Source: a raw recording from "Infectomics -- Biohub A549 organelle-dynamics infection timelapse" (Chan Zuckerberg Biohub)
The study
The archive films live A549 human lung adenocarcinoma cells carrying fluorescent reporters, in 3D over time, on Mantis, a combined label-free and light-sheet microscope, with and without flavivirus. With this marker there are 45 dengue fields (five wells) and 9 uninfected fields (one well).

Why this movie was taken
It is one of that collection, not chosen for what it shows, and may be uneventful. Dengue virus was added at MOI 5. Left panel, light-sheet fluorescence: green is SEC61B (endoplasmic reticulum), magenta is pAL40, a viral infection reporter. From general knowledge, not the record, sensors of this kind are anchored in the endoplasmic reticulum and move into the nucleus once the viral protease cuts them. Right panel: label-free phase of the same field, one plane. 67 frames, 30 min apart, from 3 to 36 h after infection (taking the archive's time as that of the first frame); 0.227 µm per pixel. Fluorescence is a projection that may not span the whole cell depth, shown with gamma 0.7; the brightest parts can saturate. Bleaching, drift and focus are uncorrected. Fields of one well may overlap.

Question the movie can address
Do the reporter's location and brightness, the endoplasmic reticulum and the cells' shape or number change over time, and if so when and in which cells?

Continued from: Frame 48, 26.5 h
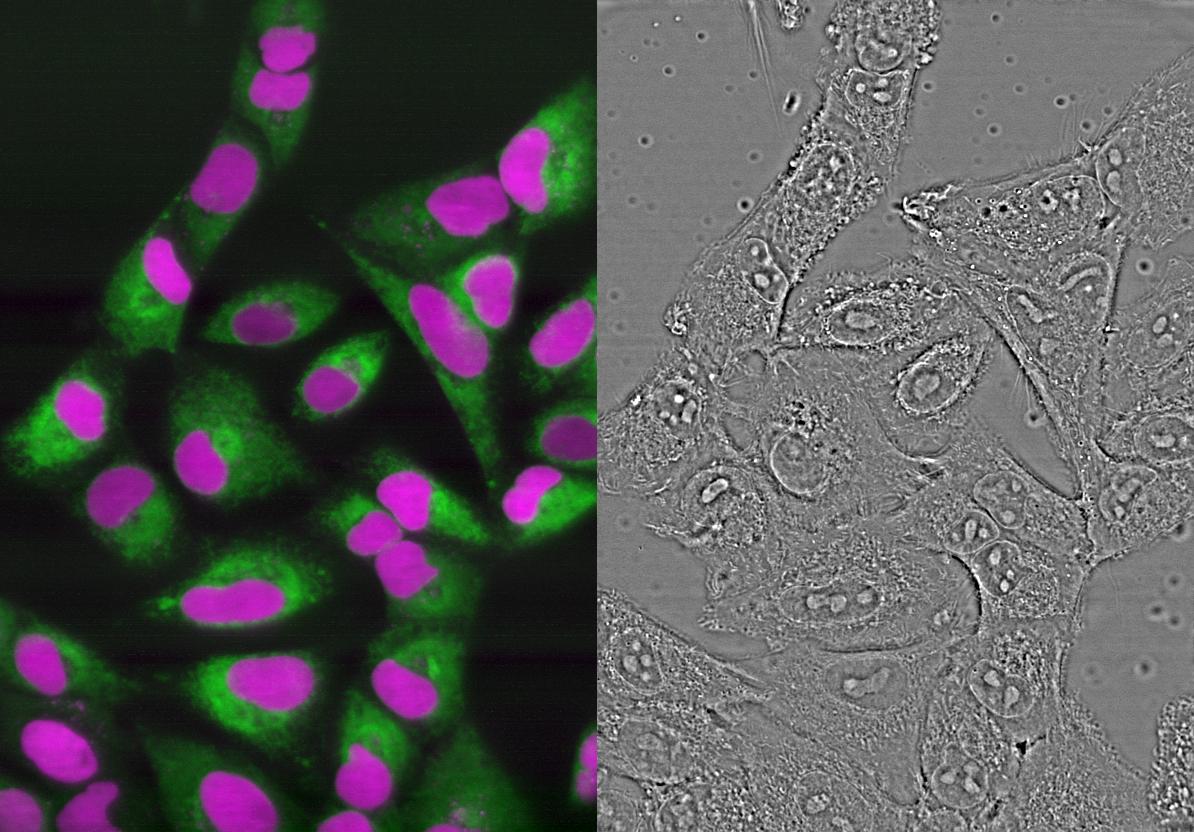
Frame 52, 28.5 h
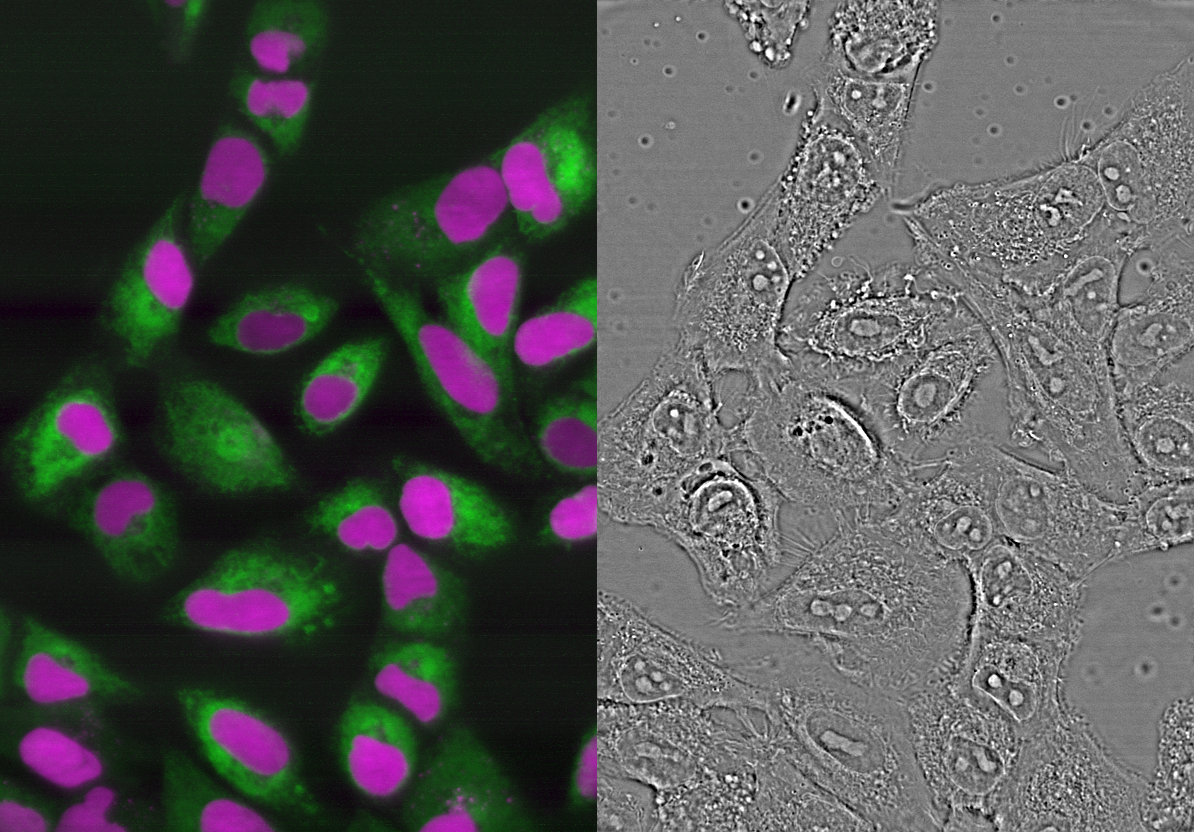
The broad, formerly folded-nucleus cell now shows the movie's most striking ER mass, and its nucleus drops out of the fluorescence again, as it did at 16–17.5 h. Its compact SEC61B patch becomes a rounded mass with a darker core beside and then over the nuclear site, while nuclear pAL40 shrinks to a sliver by 27.5 h and is essentially gone by 28.0 h. The cell never rounds for mitosis, and its cytoplasm does not fill with pAL40 as envelope rupture would predict. Phase keeps a rounded, probably nuclear outline about 18 µm across at 27.5 h, so the ER mass and nearby vesicles more probably displace the nucleus out of the imaged fluorescence depth. Degradation or leakage with rapid dilution remains possible.

The cell beside it develops dark vacuoles around its nucleus from 27.0 h, ridges form, and by 28.5 h its pAL40-filled nucleus is a notched cap over SEC61B. In other cells, flaviviruses concentrate ER in large perinuclear replication compartments (PMC10754076), and SEC61B is skewed to one side of many nuclei here but rarely in uninfected fields, so infection is a likely cause. Most cells stay spread, with no new mitosis visible.

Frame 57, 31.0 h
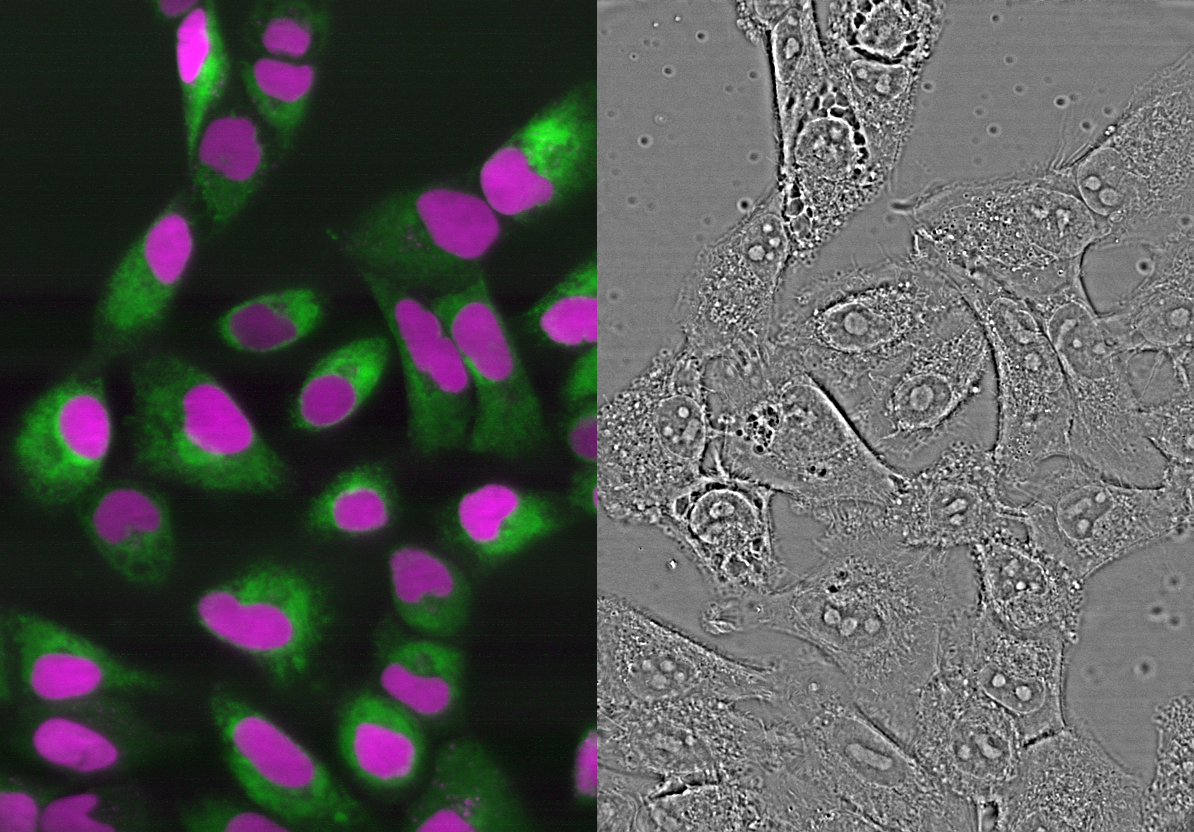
The broad cell's nucleus had been displaced rather than lost. It reappears at 29.0 h as a narrow pAL40-filled bar on the opposite flank of the SEC61B mass and is a full, bright oval by 30.0 h, no dimmer than before. Recovery this fast argues against degradation or leakage and supports a nucleus that rolled past the ER mass, out of the imaged depth and back. The rounded SEC61B mass then loosens as the thickened body flattens behind a taut edge, so this form of ER clustering is dynamic, although vacuoles persist beside the nucleus.

ER changes also appear elsewhere. In the upper central daughter SEC61B forms a bright ring about 3 µm across from 28.5 to 30.5 h, perhaps a whorl or ER around a vacuole. In the third upper-column cell, large compartments surround the nucleus by 30.5 h and spread along the cell as the upper-left cell crawls back against it; its nucleus becomes notched while retaining pAL40. Swollen endosomes, macropinosomes or dilated ER are possible. Uninfected fields of this age show little comparable change, so infection is a likelier driver than imaging stress.

On the right, the elongated cell and its neighbour slide into parallel alignment, their nuclei side by side. The central daughters remain intermediate, and I see no new mitosis.

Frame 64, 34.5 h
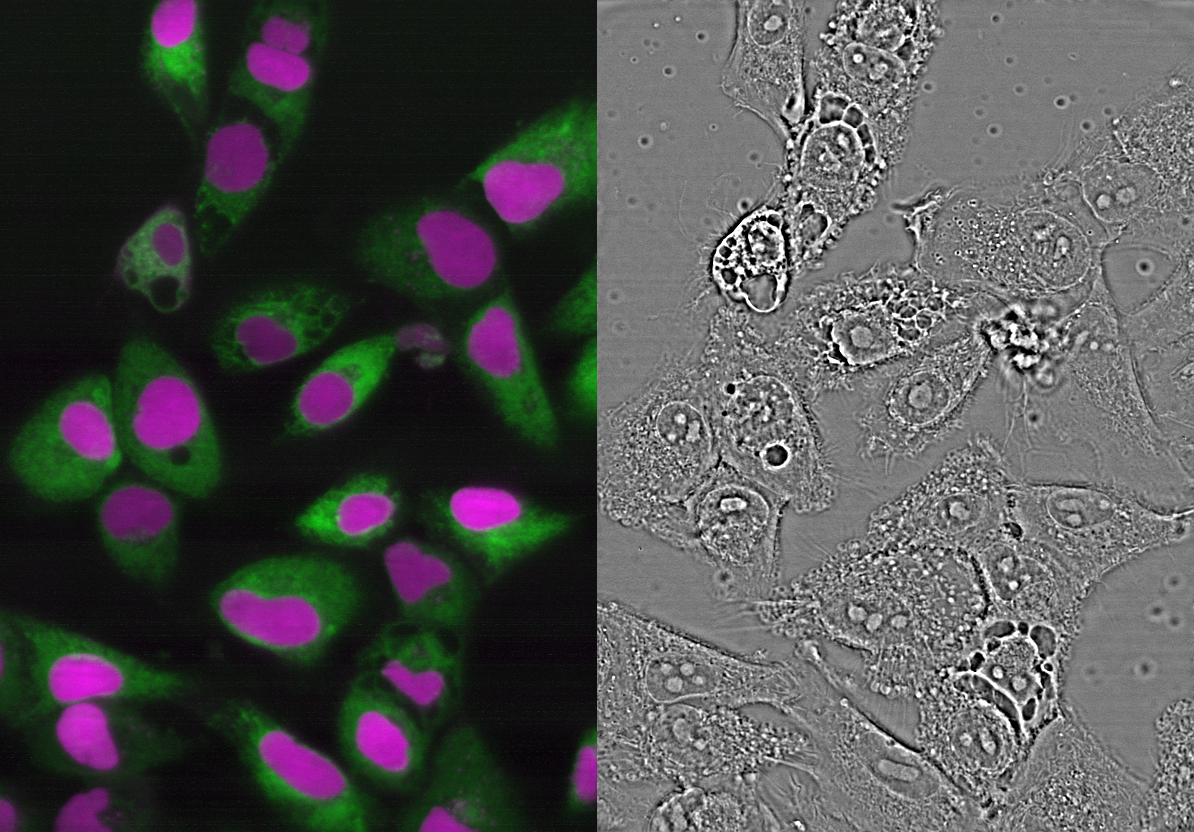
Cytopathic change now becomes overt, with the movie's first clear cell death. The elongated cell on the right is still spread at 32.0 h with a pAL40-filled nucleus, draws in on retraction fibres at 32.5 h, and by 33.0 h is a cluster of pAL40-loaded blebs that soon dim. Such rapid fragmentation resembles apoptosis, and it spares the neighbour alongside.

The cell below the upper column takes a slower route: vacuoles fill it from about 31.5 h, then it shrinks by 34.0 h as nuclear pAL40 falls and hazes the cytoplasm. Its nucleus keeps an outline among the vacuoles, so failing nuclear retention in a dying cell fits better than mitosis.

Large vacuoles also develop in the broad cell, the upper central daughter and a lower-right cell, whose nucleus is squeezed into a notched band. SEC61B outlines them, consistent with dilated ER or ER pushed around swollen endosomes. In other cells, Zika makes ER-derived vacuoles before a paraptosis-like death (PMC6971992). Uninfected fields of this age show little comparable change, so imaging stress alone is an unlikely cause. The cell below the broad cell loses its vacuoles, so the state can reverse. I see no new mitosis.

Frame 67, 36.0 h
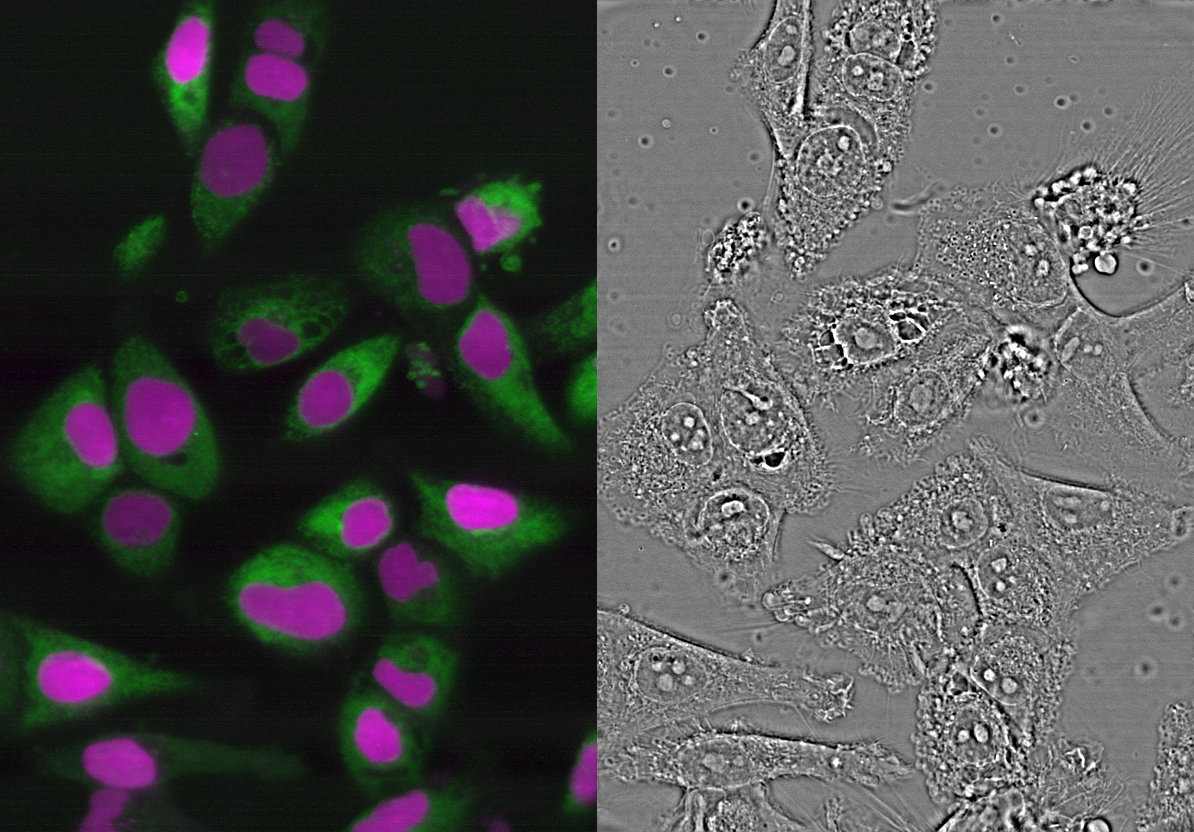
Death now spreads to more cells, but vacuolation does not predict it reliably. The shrunken cell below the upper column ruptures: its nuclear pAL40 fades by 35.0 h, a smooth balloon carrying faint pAL40 emerges at 35.5 h, and by 36.0 h only an SEC61B-bearing remnant is left. Losing the soluble reporter while ER membrane persists fits plasma-membrane failure and confirms that this was not mitosis. The upper-right cell, still spread and free of large vacuoles at 35.5 h, collapses onto retraction fibres within 30 min. SEC61B enters its blebs while pAL40 stays in an angular nucleus, which favours apoptosis over mitosis. A cell at the lower-right edge probably also dies, leaving blebs from 35.0 h.

Conversely, the third upper-column cell and the lower-right cell clear most of their large vacuoles, while the upper central daughter keeps its own. Most survivors retain nuclear pAL40 and spread ER, so probable protease activity long precedes death. Late dengue cytopathology is likely, because uninfected fields remain largely intact and still dividing at this age, although that comparison rests on one well.

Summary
Dengue translates its polyprotein at the ER, where the viral protease helps cut it. If pAL40 is the usual ER-anchored sensor, cleavage releases it into the nucleus. At 3 h these A549 cells hold pAL40 in a dim haze and in puncta, while SEC61B forms an ordinary meshwork. Nuclear pAL40 starts to build up at about 6 h in the first cell and spreads cell by cell through 16 h; the folded-nucleus cell follows, probably from about 16.5 h, but its nucleus is hidden until 18–20 h. Cytoplasmic haze fades as nuclei fill, as cleavage and import predict. Uninfected fields never show this. From about 13 h SEC61B gathers against one side of many nuclei. The cells keep crawling, pulling on each other and dividing until about 24.5 h; each division disperses pAL40, and the daughters' nuclei soon recover it. From about 24 h vacuoles appear beside nuclei, several of them reversible. Deaths begin at about 33 h, and at least three cells have fragmented, ruptured or collapsed by 36 h, while most survivors stay attached with pAL40 in their nuclei.

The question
The movie answers most of it. pAL40 relocates: typical nuclei go from about equal to the surrounding cytoplasm at 6.5–8 h to roughly seven times it by 13.5–16.5 h, whereas uninfected nuclei stay near 0.5–0.7 throughout. Onset differs between cells, and the central daughters stay intermediate. Nuclear pAL40 dims by about a third after 19.5 h; uninfected cells lose about 10–25%, so bleaching may explain only part. SEC61B also changes: by 16.5–19 h about half the measured nuclei have a flank at least twice as bright as their surroundings, against 0–4% in uninfected fields, and two other infected fields agree. Visible cells rise from about 17 at 3 h to about 30 by 13.5 h through division and migration, hold there until about 31 h, then fall to the low twenties through death and exit. All uninfected fields come from one well, and an independent viral stain is still needed.

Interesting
1. Cells with strong nuclear pAL40 still complete mitosis (12.5–13, 15–16, 20–21.5 and 23.5–24.5 h), yet I see no division after 24.5 h, while uninfected fields keep dividing to 36 h. Protease activity may spare the cell cycle at first and slow it later. I am confident of the divisions, less so of a late block, since one field is small. Counting mitoses in all fields, with viral RNA stained afterwards, would test it.

2. The folded-nucleus cell, later the broad cell, loses its nucleus from the fluorescence twice (about 16–17.5 and 28–28.5 h) and regains it. The second time the nucleus returns on the other side of a compact SEC61B mass. Viral ER clustering, as described for Zika and dengue (PMC10754076), or ordinary centrosomal organization could do this. I am fairly sure it reversed, unsure of the cause. Full-depth stacks with NS3, double-stranded RNA and centrosome markers would help.

3. Vacuolation and death are tied to infection but only loosely to each other. Both are prominent in the infected fields compared and scarce in uninfected ones, so imaging alone is an unlikely cause. Yet two cells clear most of their vacuoles and the upper central daughter survives with them, while the upper-right cell collapses without large ones. Separate stress pathways are possible; few cells support this. Endosome and ER-lumen markers with caspase reporters would test it.

